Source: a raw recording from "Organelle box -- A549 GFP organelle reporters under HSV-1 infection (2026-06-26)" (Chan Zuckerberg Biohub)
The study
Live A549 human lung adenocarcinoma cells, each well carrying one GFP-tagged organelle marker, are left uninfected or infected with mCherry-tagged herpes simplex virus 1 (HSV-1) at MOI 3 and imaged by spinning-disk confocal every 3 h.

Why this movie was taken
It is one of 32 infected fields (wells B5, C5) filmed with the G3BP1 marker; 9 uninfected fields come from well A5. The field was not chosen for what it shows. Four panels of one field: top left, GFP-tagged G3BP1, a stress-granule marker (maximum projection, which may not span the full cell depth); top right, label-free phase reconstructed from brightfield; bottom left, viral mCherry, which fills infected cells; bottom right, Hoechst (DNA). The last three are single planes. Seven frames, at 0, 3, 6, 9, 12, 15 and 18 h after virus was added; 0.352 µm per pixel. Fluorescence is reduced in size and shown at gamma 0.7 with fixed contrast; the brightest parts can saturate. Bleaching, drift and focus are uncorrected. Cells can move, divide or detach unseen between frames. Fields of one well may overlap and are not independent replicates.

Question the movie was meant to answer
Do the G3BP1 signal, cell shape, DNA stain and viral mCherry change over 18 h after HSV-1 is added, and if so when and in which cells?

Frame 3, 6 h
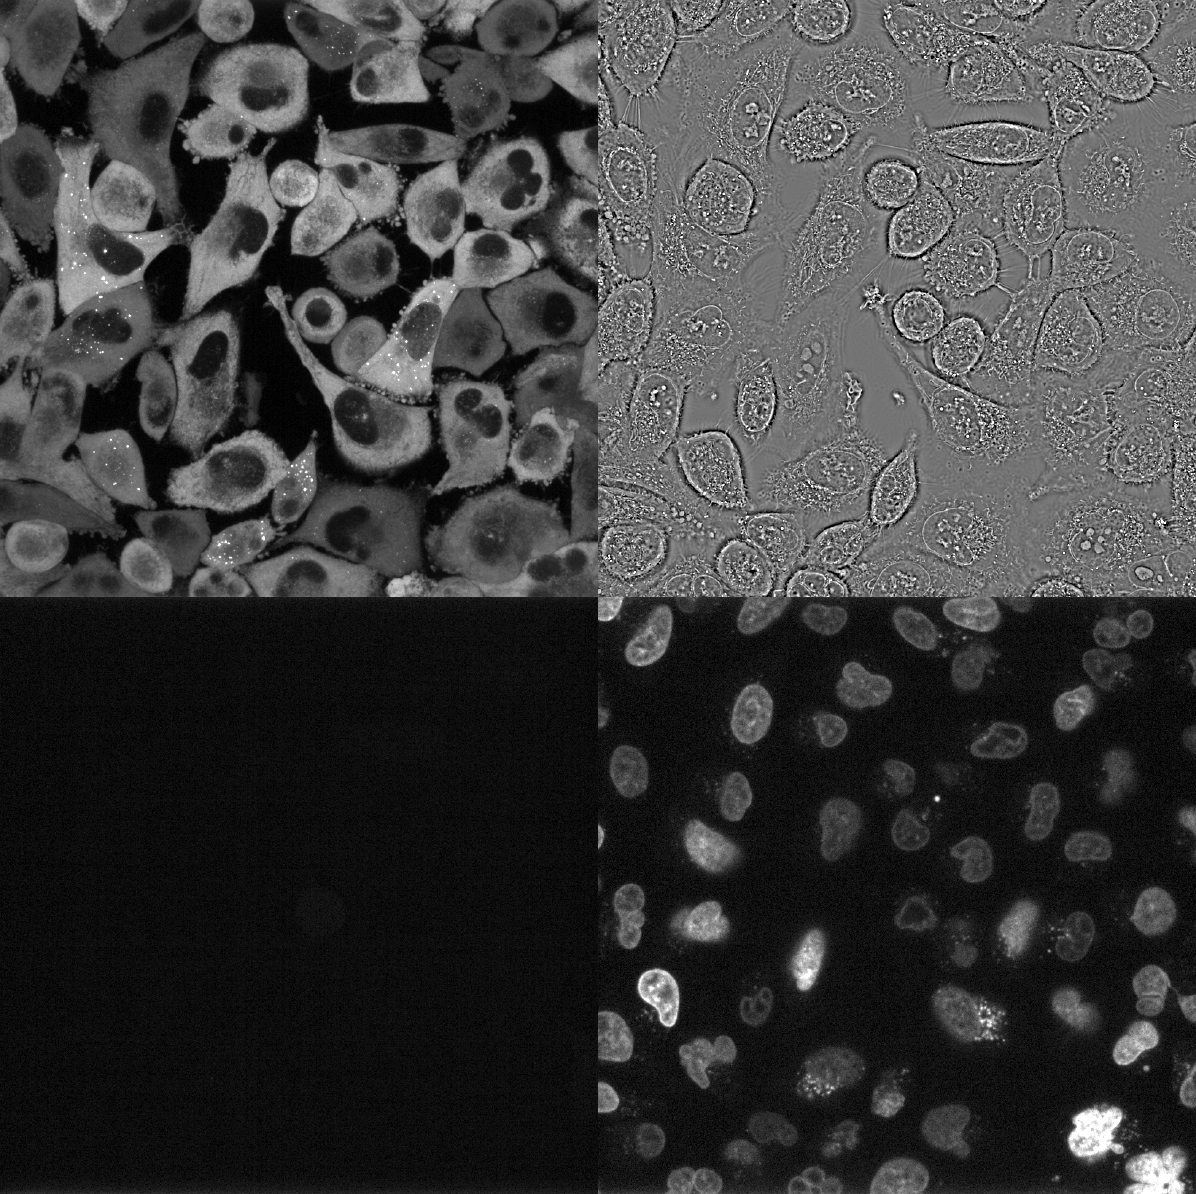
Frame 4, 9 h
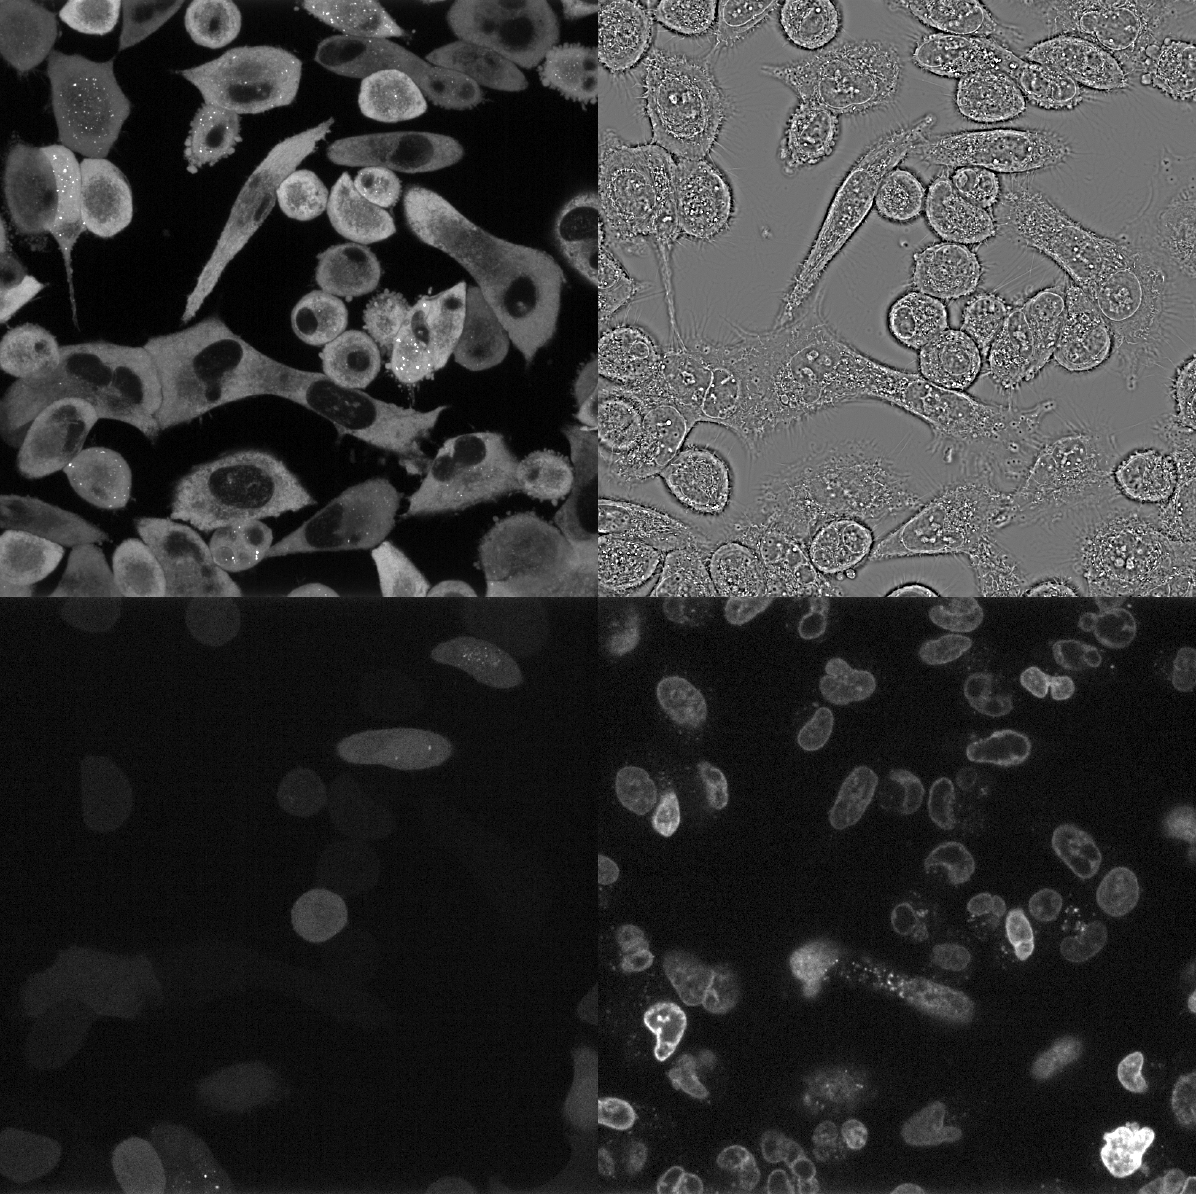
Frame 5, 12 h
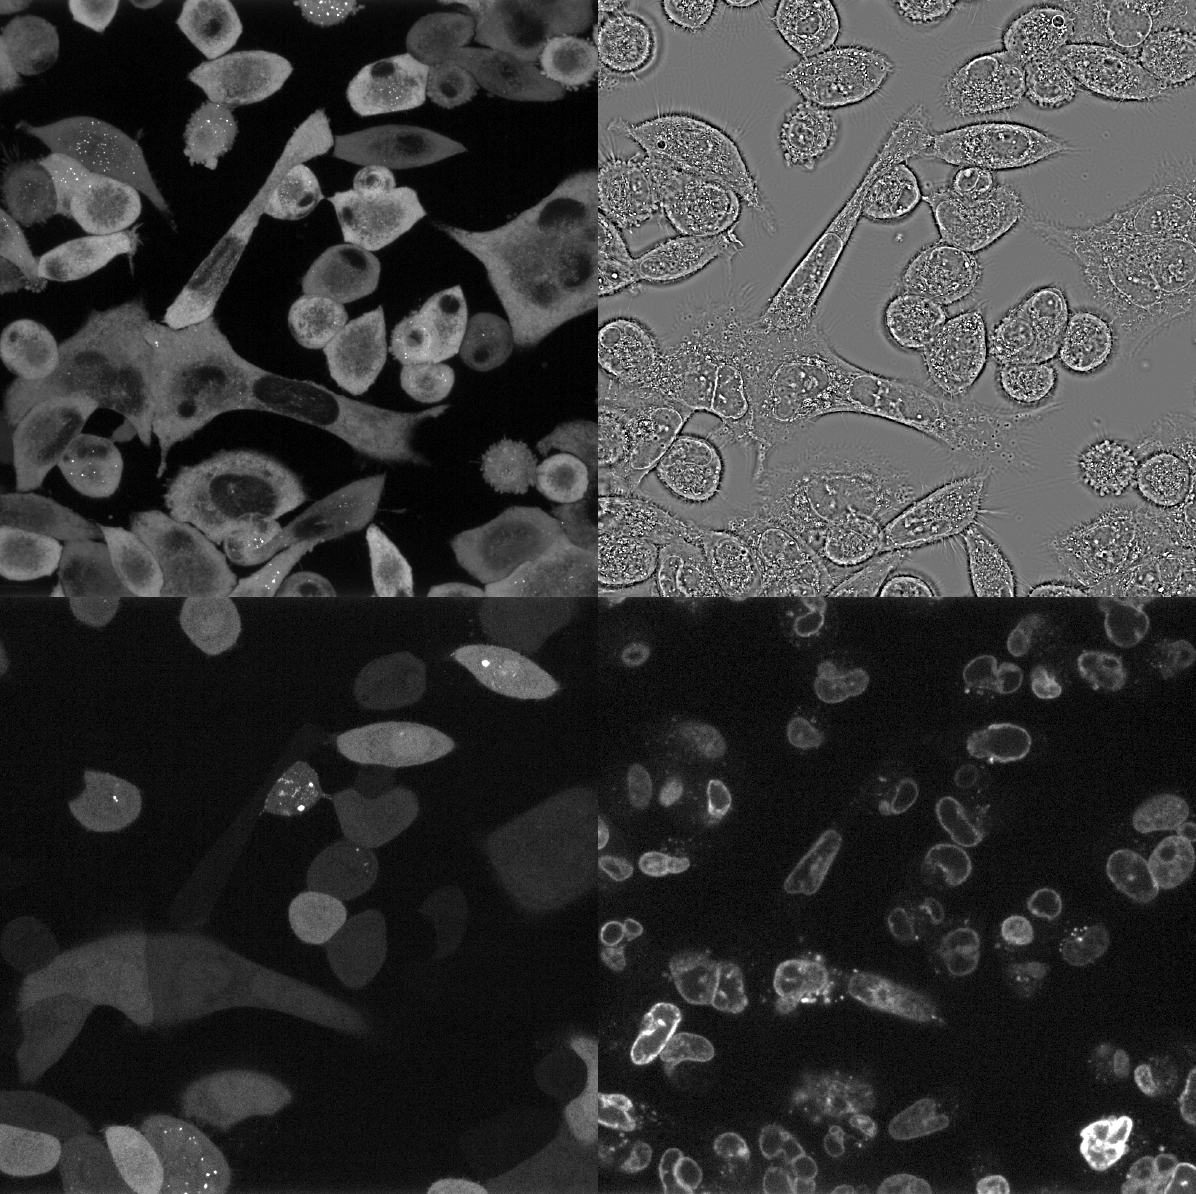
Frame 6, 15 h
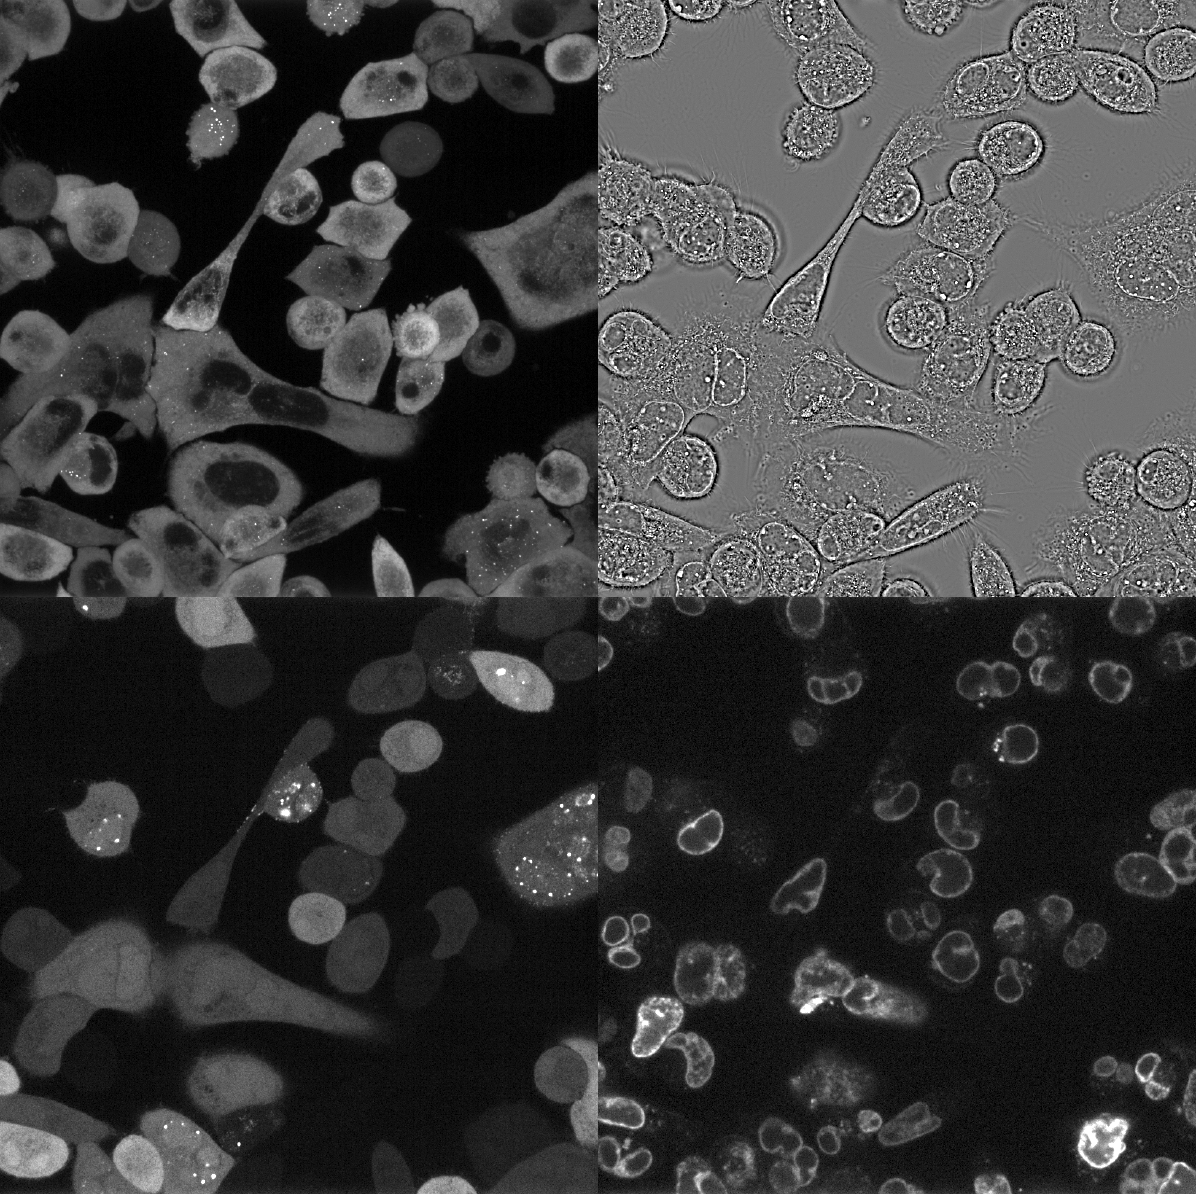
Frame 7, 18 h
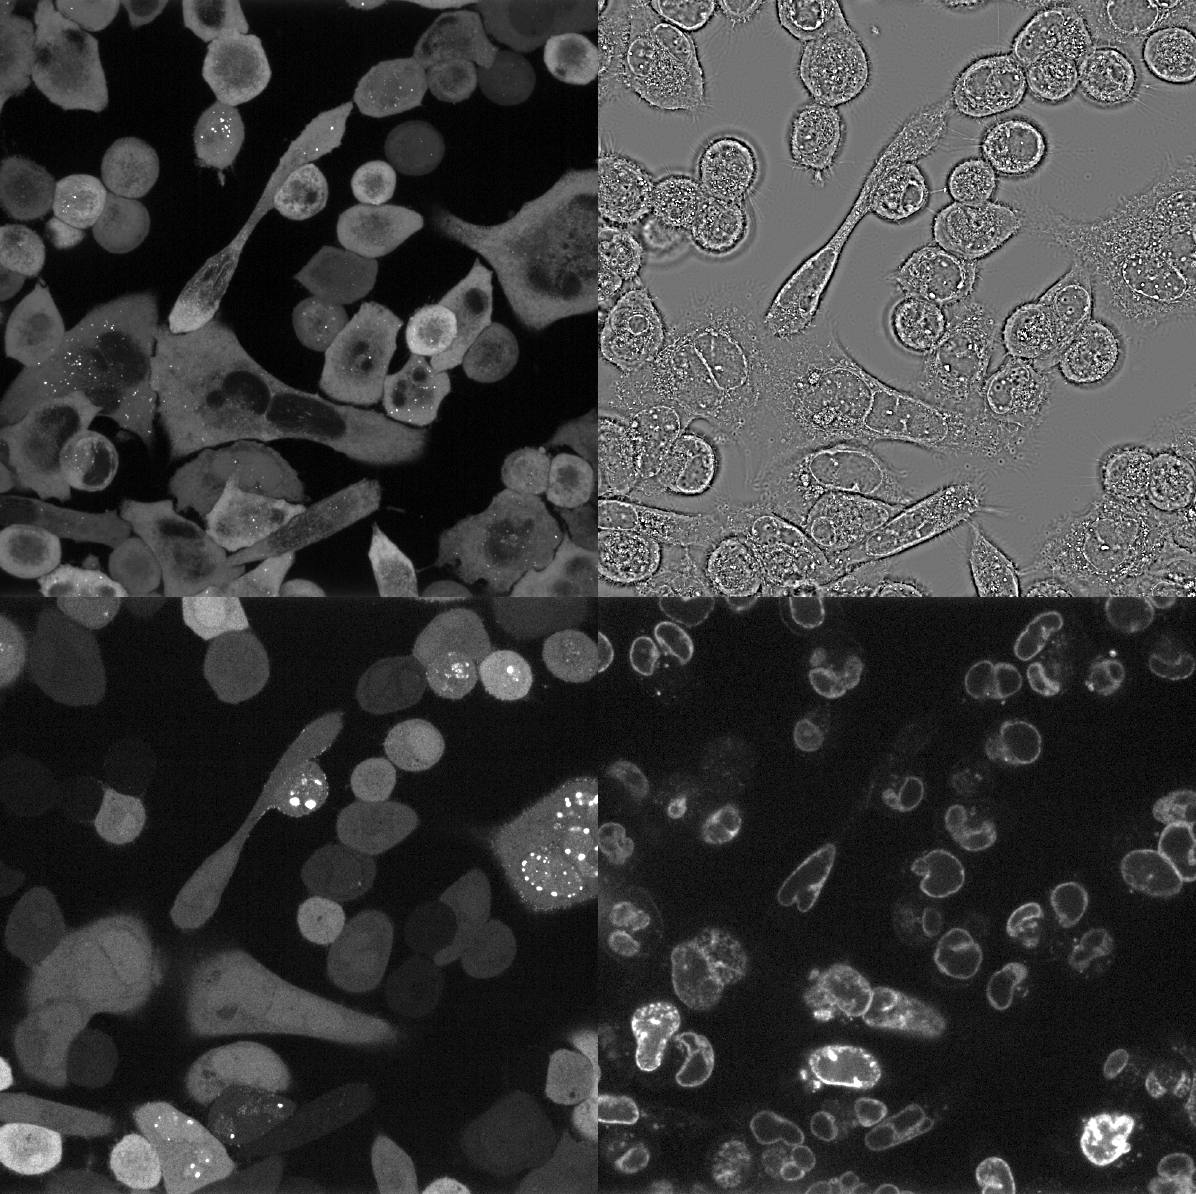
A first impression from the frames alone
G3BP1 condensation comes before or excludes reporter expression early, then the exclusion breaks down. Seen: at 6-12 h the most granule-rich cells lack clear mCherry while strong expressors are mostly diffuse. By 15-18 h some granule-bearing cells become positive with foci retained, a central cell loses its foci and then gains faint mCherry, and some established positive cells acquire foci. Inference: foci may mark a delayed or restrained early phase, with a separate second wave in late infection. Direction of cause is unresolved: viral antagonism could dissolve foci, or translation arrest or mRNA decay could hold back the reporter.

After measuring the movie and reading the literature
Cells with stress-granule spots light up later
After herpes simplex virus is added, a minority of lung cells gather a stress-granule protein into bright spots, and only 3 of 21 such still-dark cells had switched on the virus's red reporter three hours later, against 41 of 61 spot-free dark cells, although most of both groups did so by 18 h.

Not testable here, and needed for the reader's interpretation: whether cells were already infected when foci formed, and whether foci hold back the virus or the virus dissolves foci. What follows is order and association in 4 of 32 infected fields from two wells.

G3BP1 normally lies diffusely in the cytoplasm and condenses into foci when translation is arrested. Foci-positive cells (four or more foci) appear from about 6 h in all four infected fields and in neither of two uninfected fields. They are plain to the eye; control cells show only an occasional perinuclear dot.

In the main field no foci-positive cell was mCherry-positive at 9 or 12 h (0/5 each), when 43% and 72% of foci-free cells were. At 15-18 h most were positive (3/4, 5/6). Pooled within fields, the negative association is strongest at 9-12 h and weaker but present at 18 h; one field, C5_10, does not show it.

Tracking gives the order. Of cells dark at 9 h, 3 of 21 with foci had switched on by 12 h, against 41 of 61 without; by 18 h, 16 of 21 against 56 of 61. The 12 h gap survives stricter cuts. The 15 and 18 h gaps are not significant at the low cut for strictly dark cells, though they are at a brighter cut. So 'delay' of about one frame fits better than 'exclusion'. All 16 foci-positive cells that turned on had three or fewer detected foci when first positive (hand count), as in the reader's central cell.

Some results speak against a simple story. Foci also fade in three of five cells that stay dark to 18 h, and picking cells at high foci guarantees some decline. Early expressors showed no foci beforehand at this sampling. Chromatin shape does not separate dark cells with and without foci, so foci may only mark cells infected later or with less virus. Late gain of foci in positive cells is rare, 10 of 204 intervals against 2 of 36 in dark cells, so a second wave is not established.

Maximum projection of GFP against one mCherry plane could misassign foci or miss reporter, and 3 h gaps hide short episodes. Controls projected the same way have no foci-positive cells, and no red signal shows in bright foci cells.

No paper accompanies the record. Nearest is G3BP1-GFP A549 cells with reporter Sendai virus, where granules follow the reporter and it fades. HSV-1 induces GFP-G3BP1 granules at 24-36 h in HT1080 cells. What is left as new is the per-cell order: foci first, HSV-1 reporter later.

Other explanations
1. Stage marker only (about 30%): foci mark cells infected later or with less virus, with no restraint. For: chromatin edge/centre Hoechst in dark foci+ cells (median 0.71) does not differ from dark foci- cells (0.78, p=0.14); mCherry+ cells are at 0.97-1.20, controls 0.47 (9 h). Foci- dark cells may already be nearer onset. Not excluded.
2. Uninfected bystanders reacting to inoculum or neighbours and infected later (about 15%). For: no reporter at the time of foci; 5/21 still dark at 18 h. Against: 16/21 later express. Not excluded.
3. Virus dissolves foci as early proteins are made (a possible mechanism within the main explanation). For: 16/16 have few detected foci at first positive frame. Against: foci also fade in cells that stay dark, and some positive cells hold or gain foci.
4. Artefact of projection, segmentation or display (about 5%). GFP is a maximum projection while mCherry is one plane, so an overlying cell could lend foci or the plane could miss reporter; 3 h sampling misses short episodes. Against: zero foci+ segments in projected controls; foci+ cells are not smaller (3635 v 3374 px) or dimmer in GFP (293 v 244; medians, untested); without edge cells the gap is 3/21 v 26/38. No red signal is visible in bright foci+ dark cells (by eye), against bleed-through. Controls are sparser, and their chromatin index may differ with density.
5. RNase L bodies rather than stress granules: one marker cannot tell.

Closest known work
Nearest: PMC10695362 (opened). G3BP1-GFP A549 cells filmed with reporter Sendai virus: granules are dynamic and granule-positive cells have reduced viral protein. Same cell type, marker and anticorrelation. Differs: RNA virus with copy-back genomes, and there the reporter came first and was lost as granules formed. What is left as new: in reporter HSV-1, foci come first and predict later onset in tracked cells.

PMC13431489 (opened): GFP-G3BP1 HT1080 cells, HSV-1 MOI 1; granule-positive fraction rises at 24 and 36 h, needs live virus, goes with low translation, and is said to vary over infection. Differs: no per-cell viral reporter in the passages read, later times.

PMC4810271 (opened; review): HSV-1 F and KOS and HSV-2 said not to accumulate stress granules; vhs mutants do late. Here a minority show foci transiently; virus genotype unknown.

PMC11083458 (opened): vhs homologues without mRNA decay induce G3BP1 granules; ectopic expression.

PMC12011305 (opened): ADAR1 loss lets PKR arrest limit HSV-1, including in A549; no granule tracking in passages read.

PMC5676043 (opened): HSV-1 single-cell live proteomics; text search found no G3BP or stress granule.

Abstract only: PMC7008361 (small RNase L bodies); PMC5671993 (HSV-1 onset varies over 3 h between cells). PMC6052315 could not be opened.

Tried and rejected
A first spot detector counted texture, rims and blebs and did not separate controls from infected fields. A tighter one still picked nuclear and rim points; rim and nucleus exclusion gave zero foci+ controls. One analysis returned no output and was rerun. GFP level as confound: rank correlation with mCherry ranges from -0.37 to 0.36 and is near zero in most fields. Chromatin margination as proof of infection was inconclusive: dark cells of both groups exceed controls, but wells differ in density. The 6-9 h link is weak: 109 complete tracks, 9 foci+. A distinct second wave was not supported: 10/204 in positive cells against 2/36 in dark cells. An earlier draft said foci were below the 9 h value by 15 h in 19 of 21 cells; the recount gives 20 of 21.

